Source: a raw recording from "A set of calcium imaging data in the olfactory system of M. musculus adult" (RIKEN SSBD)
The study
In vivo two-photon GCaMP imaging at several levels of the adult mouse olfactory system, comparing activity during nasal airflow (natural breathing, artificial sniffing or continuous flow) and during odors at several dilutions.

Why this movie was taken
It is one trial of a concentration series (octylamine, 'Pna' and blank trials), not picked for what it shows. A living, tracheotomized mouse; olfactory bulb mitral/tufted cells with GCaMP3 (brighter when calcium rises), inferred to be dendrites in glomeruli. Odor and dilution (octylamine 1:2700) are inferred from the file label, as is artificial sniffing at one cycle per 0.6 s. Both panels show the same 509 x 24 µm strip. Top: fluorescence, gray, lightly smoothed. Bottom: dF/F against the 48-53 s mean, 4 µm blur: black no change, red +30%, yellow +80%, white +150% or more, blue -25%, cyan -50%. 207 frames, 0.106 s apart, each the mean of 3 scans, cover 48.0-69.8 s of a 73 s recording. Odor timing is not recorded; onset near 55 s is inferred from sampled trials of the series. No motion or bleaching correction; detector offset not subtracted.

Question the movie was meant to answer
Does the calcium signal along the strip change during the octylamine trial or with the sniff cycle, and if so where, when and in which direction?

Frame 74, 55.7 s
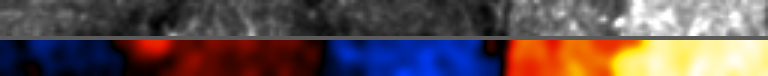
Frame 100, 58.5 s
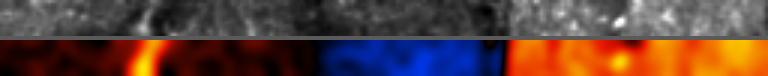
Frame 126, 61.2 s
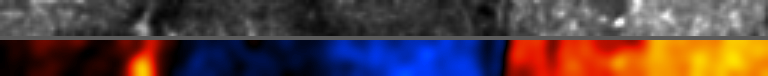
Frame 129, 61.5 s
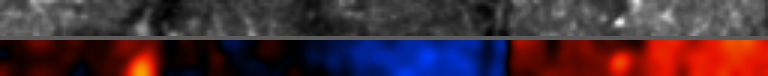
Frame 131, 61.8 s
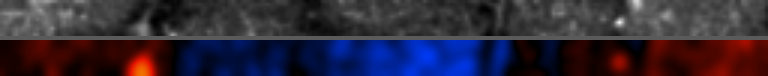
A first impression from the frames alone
One neuron's process and body activate about 2 s apart, and only the body carries the second rise clearly. Seen: the upper end brightens from 55.3 s, the lower part from about 57.2 s, and the body nears 100% at about 60.4 s, long after the glomeruli peaked. The upper part dims from about 61 s. The body dips at 62.0-62.2 s, rises again to about 75% near 64 s and fades by 67-68 s. Known: spikes normally spread within milliseconds, so this delay is not conduction time. Inference: an early local dendritic calcium signal that later crosses spike threshold, a plateau or slow neuromodulation, or a glial calcium wave if this is not a neuron. The two bright parts could also belong to two crossing cells: the early patch lies slightly to one side of the later body.

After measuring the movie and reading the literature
Late-firing cell beneath an early local glow
In four of four odor trials one small nerve cell starts 1.5 to 3.6 seconds after a broad glow at the far end of its visible branch, but its visible branch and body then rise almost together, so the glow is probably another source or the cell's own unseen endings, not a slow signal travelling down the branch.

What the claim needs first. Whether the glow at the tip belongs to this cell cannot be decided here: it needs a z-stack with sparse labelling. One measurement goes against my reading: in the top 5 µm of the strip the early signal is peaked near the process in 3 of 3 octylamine trials (ridge fit 0.29-0.77 of the late amplitude). It is also about twice as wide as the process there (17-21 against 9-11 µm), so tip and surroundings cannot be separated.

The first reader's timing is right. At 1:2700 a patch at the top edge rises at 55.2 s; the body is flat until 57.3 s, peaks at 60.3 s, dips at 62.1 s, peaks again at 64.2 s and fades. The delay occurs in 4 of 4 odor trials (2.1, 2.0, 1.6 and, for Pna, 3.6 s) and not in the one blank. Focus, drift or repeated frames do not explain it.

The reading that process and body activate two seconds apart fails for the shaft. Eight µm and more below the edge, the early signal has no process shape in 3 of 3 octylamine trials (-0.016 to -0.054 of late amplitude), and an added 15% ridge would have been detected. Pna is too noisy for this test. With local background removed, the shaft and body half-rise within 0.08-0.24 s of each other in octylamine and about 0.65 s, noisily, in Pna. The second rise is carried at 0.70-0.80 of the first from 5 µm below the edge to the body in the main movie, so it is not the body's alone.

The patch follows the rightmost odor-driven territory (r 0.76-0.96); the body does not (-0.20 to 0.50). I infer neuropil of an active glomerulus, possibly the cell's own parent. Optical section thickness and the narrow strip can place such neuropil over the tip, and the color panel's 4 µm blur makes the two look continuous. Averaging three scans (0.1 s) could not create a two-second delay.

What remains is one late cell, probably tufted or juxtaglomerular. It starts earlier at 1:300 (56.7 s) than at 1:900 or 1:2700 (57.4, 57.3 s), one trial each. In the main movie the dip comes as the rightmost territory falls (half by 61.7 s). Early inhibition with release is untested. Nearest known is PMC4219419: seconds-late, slow and occasional off-responses in mitral cells and glomerular interneurons; PMC8059884 finds tufted compartments near-synchronous. New is only this cell's course. The source paper was not accessible.

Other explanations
A) One neuron, early local calcium in its tip or tuft, then delayed firing: about 15%. For: early signal peaked near the process in the top 5 µm in 3 of 3 octylamine trials. Against: wider than the process, absent from the shaft 8 µm and more below the edge. Deciding test (z-stack, sparse label) cannot be run here.
B) Glial calcium wave: about 3%. For: seconds-long, little sniff-band power in the body (0.12; left territory 0.90-0.95). Against: no travelling front beyond 0.1-0.7 s in the shaft, repeatable latency, single-dendrite shape. Cell type itself untested.
C) Axial motion: about 1%. Against: stable landmarks, body visible at rest, same course in 4 of 4 odor trials, none in the blank.
D) Display blur or averaging: about 1% for the delay. The 4 µm blur of the color panel does worsen the mixing of patch and process, but the gray panel shows both.

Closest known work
Nearest: PMC4219419 (opened, passages). GCaMP3 in mouse tufted, mitral and glomerular interneurons; with 15 s odors only about 25% of mitral and interneuron responses peaked within 3 s, some rose slowly, mitral cells occasionally had off-responses, almost 1000 external tufted cell-odor pairs had none. Same: seconds-late single-cell responses. Differs: somata in populations. Left as new: only this cell's course, delayed rise, dip and second rise in one neuron beside an early patch, over three dilutions.
PMC3578271 (opened, passages): juxtaglomerular ON, OFF and inhibited cells. Same: offset activity. Differs: the OFF example responds to offset, without the delayed ON phase seen here.
PMC8059884 (opened, passages): tufted glomerular, dendritic and somatic calcium near-synchronous, soma slightly slower. Same: small dendrite lead. Differs: no 2 s delay.
PMC5890244 (opened, passages): sister mitral/tufted cells differ in timing despite shared input; electrophysiology, awake, sniff scale.
PMC6597857 (abstract only): sub-second timing across cell types.

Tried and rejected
Two-component NMF: failed once, then split early and late parts, but its early part has a tail along the process in 900 and 300, which goes against clean separation. Subtracting the early map: partly circular, its near-zero early residual is by construction; replaced by template-free local contrast. Its tip half-rise leads (0.3-0.75 s before the body) are therefore not relied on. Lag fits put the process 0-0.42 s ahead of the body, with little gain in R2. My first report said that the lag sign was misprinted; it was not. Registration failed for one epoch of 300. Sniff-band power in small ROIs is weak evidence. Pna cannot test the absence of early shaft signal: its 15% injection only moved the estimate from -0.167 to -0.017.

